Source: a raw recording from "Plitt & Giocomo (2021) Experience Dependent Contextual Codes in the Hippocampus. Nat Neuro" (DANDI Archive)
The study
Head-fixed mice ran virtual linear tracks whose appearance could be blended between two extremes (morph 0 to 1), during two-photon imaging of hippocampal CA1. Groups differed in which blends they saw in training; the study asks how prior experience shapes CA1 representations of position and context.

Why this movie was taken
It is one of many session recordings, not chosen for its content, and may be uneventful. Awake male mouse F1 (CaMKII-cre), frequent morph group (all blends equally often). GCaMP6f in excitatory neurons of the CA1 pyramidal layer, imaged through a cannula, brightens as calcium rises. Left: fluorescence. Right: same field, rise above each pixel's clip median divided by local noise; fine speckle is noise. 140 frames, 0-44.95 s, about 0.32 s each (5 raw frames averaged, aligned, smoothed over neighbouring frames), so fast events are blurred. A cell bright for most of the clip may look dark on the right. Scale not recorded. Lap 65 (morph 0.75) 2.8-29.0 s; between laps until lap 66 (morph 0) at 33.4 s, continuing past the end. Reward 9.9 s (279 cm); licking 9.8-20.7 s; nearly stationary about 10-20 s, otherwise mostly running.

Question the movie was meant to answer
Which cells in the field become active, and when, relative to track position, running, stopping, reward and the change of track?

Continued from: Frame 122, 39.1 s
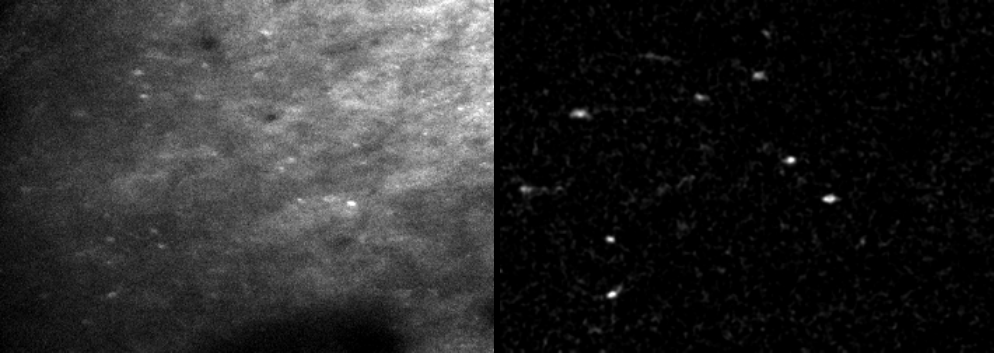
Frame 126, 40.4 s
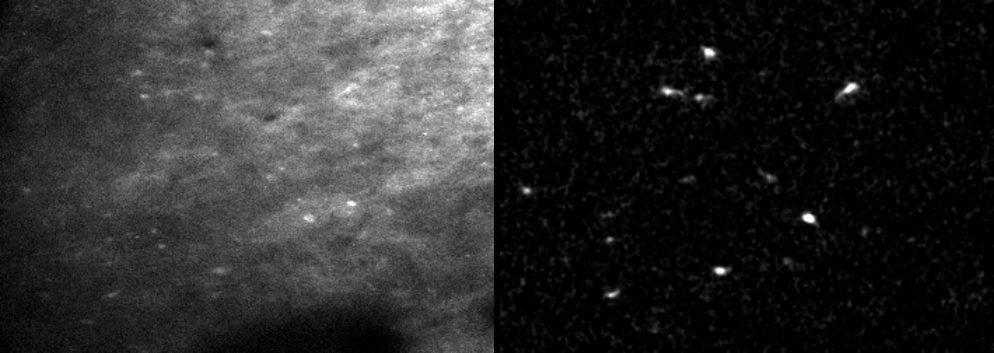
CA1 replaces most of its active set in two steps, and the second is an almost joint recruitment of several cells about seven seconds into the morph 0 lap. First, three cells bright at 39.1 s fade to traces by 39.8 s. Meanwhile the source with the thin extension strengthens, and its process brightens along a longer, curved path before both weaken by 40.4 s. This shared time course supports a dendrite of that cell, filled by back-propagating spikes. The same source with the same curved process fired in lap 65, peaking at 6.5-6.8 s. Both peaks fall near 140-160 cm, although the mouse took about 4 s to get there in lap 65 and about 6 s here. That is what a place field kept across the two tracks would give, and it fits elapsed time less well. Another cell, faint at 39.5 s, is strong from 39.8 s.

Then three sources, faint at 40.1 s, are strong at 40.4 s, and an elongated one, barely above noise at 40.1 s, rises as steeply. The elongated source and one compact source clearly match raw fluorescence. A weaker neighbour stays active throughout, so the field has not simply shifted.

None of these four was strong on this stretch in lap 65, so the clustered onset could reflect cells with morph 0 fields near one landmark, or a shared drive from speed or anticipation. Smoothing blurs their exact order.

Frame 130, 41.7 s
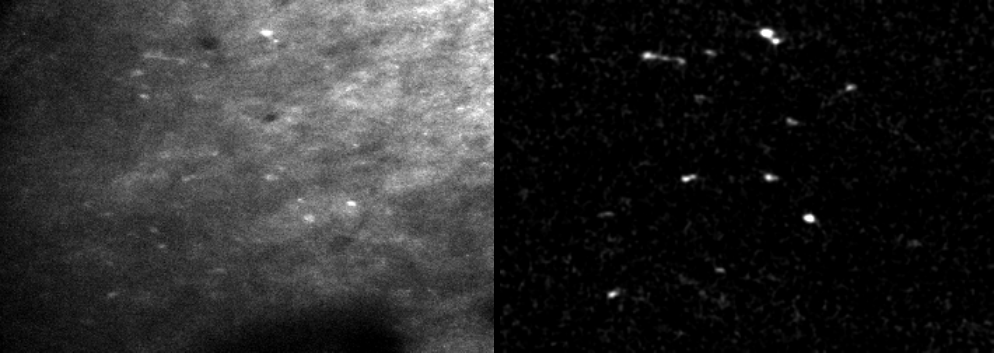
CA1 takes another step through its morph 0 sequence, and the cells recruited together at 40.4 s now part company. One compact source fades first, to a trace by 41.4 s. Another, along with the elongated source, is at its strongest through 41.1 s, dims at 41.4 s and is down to about a third of its peak by 41.7 s. A third compact cell, also bright in raw fluorescence, outlasts them and is only starting to shrink. These unequal endings weaken the case for one brief shared drive and better fit fields of different lengths, though burst size also affects how long calcium lingers.

A tapered source, faint at 40.4 s, is strong from 40.7 to 41.4 s and then loses its thin end first; it is probably a soma with its proximal dendrite. As these decline, the touching pair that was long active in lap 65 comes back strongly from 41.1 s, after only weak bouts earlier in this lap. The mouse is then near 190 cm, inside the stretch where the pair fired in lap 65, so at least part of a field may be shared. A thin strand, up at 41.4 s, is clear in raw fluorescence by 41.7 s. It joins two brighter ends, so it may be a dendrite in the focal plane. Another source, weak throughout, strengthens last. Position, speed and time still change together for most of these cells.

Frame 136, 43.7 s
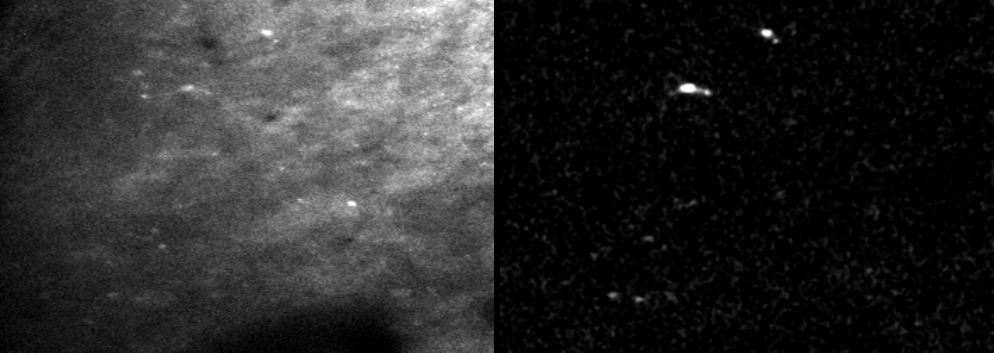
CA1's morph 0 sequence thins to a few active sources, then one cell fires a strong burst about ten seconds into the lap. The third compact cell from the joint recruitment dims by 42.0 s and is nearly gone by 42.4 s. The strand loses its thin middle by 42.4 s and leaves only traces at 42.7 s, consistent with a dendrite clearing calcium or simply sinking into noise. The touching pair stays bright, but its smaller member weakens by 43.7 s while the larger holds, so these may be separate cells.

Weaker bouts still follow in turn: one source peaks at 42.0 s, a field-edge source at 42.4 s and another compact one at 43.0-43.3 s.

The bursting cell is undetectable at 42.7 s, barely visible at 43.0 s, strong at 43.3 s and the brightest by 43.7 s, when raw fluorescence shows thin extensions on both sides. These are probably dendrites filled by back-propagating spikes. It is the site that switched on abruptly at 24.3 s, when the mouse was running near 345 cm; now it fires near 260-275 cm and more strongly. Its steep rise suggests a burst, perhaps on entering a place field that lies elsewhere on this track, though a speed change or two fields in one cell remain possible.

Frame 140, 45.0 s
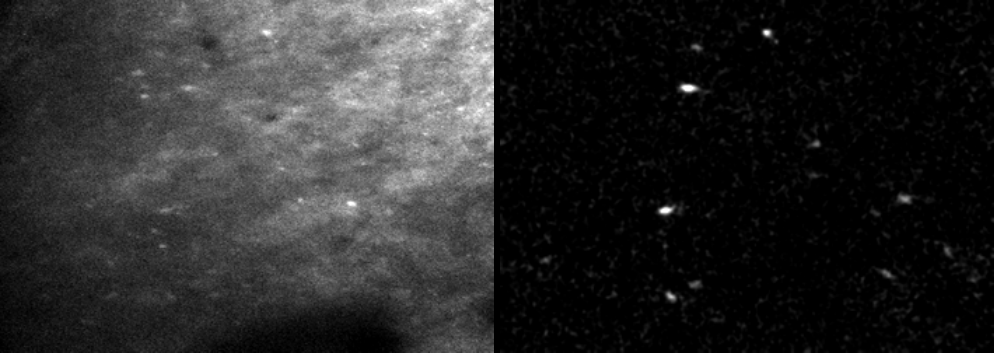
CA1 is still handing activity on when the recording ends, about 11.5 s into the morph 0 lap. The cell that burst at 43.3-43.7 s holds to 44.0 s, then declines slowly and is still clear at 45.0 s. Its extension is almost lost by 44.6 s, as expected if a dendrite clears calcium faster or a weaker signal reaches noise first. The touching pair also shrinks.

A new cell takes over: a faint strand at 43.7 s gains a compact end at 44.0 s, which is strong from 44.3 s with a raw match. The strand is probably its dendrite, perhaps active slightly earlier, though smoothing blurs that order. Another compact source peaks at 44.3 s and fades, while one distant weak source gives way to another.

Across the clip, both runs recruit staggered sets of cells, whereas most of the stop is quiet. That fits place coding gated by running, but one lap per morph cannot separate position, speed and time, or demonstrate remapping.

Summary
CA1 pyramidal cells fire in bursts that admit calcium, and GCaMP6f shows each burst as a flash fading over about a second. At any moment only a few cells in the field are active. During lap 65 (2.8-9 s) the active set kept changing: some cells held for seconds, others flashed briefly, and nearly the whole set had turned over before reward. Around reward and stopping (9.9-11.6 s) these cells fell silent and another group fired together, fading by about 12.9 s. The stop then stayed mostly quiet, apart from isolated bouts at 13.3-15 s and from about 19.1 s, the latter outlasting the return to running. A second sequence ran from about 21.3 s and thinned by 26.8 s. Separate bouts spanned the lap's end, followed by only modest transients until 33 s. Morph 0 then recruited staggered sets to the end, with a grouped onset at 40.4 s. Several of its cells had already fired in or before lap 65. Excitatory drive gated by inhibition and running state probably selects these cells.

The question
Partly answered. The movie shows which sources become active and when, at roughly 0.3 s resolution. Running brings staggered turnover (4.9-9.1, 21.7-25.5 and 33.6-45.0 s), although running at 26.8 s accompanied little activity. Reward and stopping coincide with the end of one sequence and a grouped bout near 11.3 s; most of the later stop is quiet despite licking (15.5-18.4 s). Over the stretch of track sampled in both laps (to about 280 cm), about 25 sources were strong in lap 65 and 30 in morph 0. Only four were strong in both, about what chance would give. One of these, with a curved dendrite-like process, peaked near the same position (about 140-160 cm) although it took about 4 s to reach in one lap and 6 s in the other, which favours position over elapsed time for that cell. Another shared cell fired at clearly different positions. Low overlap is expected of remapping but does not demonstrate it: single laps on the same track in two other mice overlapped no more. Not every source is necessarily a separate cell.

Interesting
1. Several sites fire in more than one setting. The touching pair that was active through most of lap 65 (4-10 s) returns weakly at 36.5 and 38.2 s and strongly from 41.1 s. The source at 0.0 s fires again at 36.9-39.1 s, the pre-lap source returns before reward (8.7 s), and the site active at 24.3 s bursts at 43.3 s. These could be cells with several fields, fields that moved, or firing off the track. I am confident of the shared sites, less of shared identity; segmentation and many-lap maps would test both.

2. A process-bearing source and a separate neurite-like strand rise together just after lap onset (3.2 s), on stopping (11.3 s) and weakly at 14.2-14.6 s. Two other sources from the lap 65 onset are faintly visible again as lap 66 starts (33.6 s). The fixed structure of the field does not change at these moments, so a focus shift is unlikely. Shared input at behavioural transitions, or ripple-related firing during the stop, could explain it. Confidence in the coactivity is moderate, in its cause low; simultaneous field recording, unrewarded stops and faster imaging could separate these.

3. Thin processes brighten with compact sources but often vanish first (38.8, 42.4, 44.6 s), as does the smaller lobe of the 13.9 s source. Faster dendritic calcium clearance is possible, but so is weak signal reaching noise. Confidence is low to moderate; sparse labelling and normalised decay fits would test it.

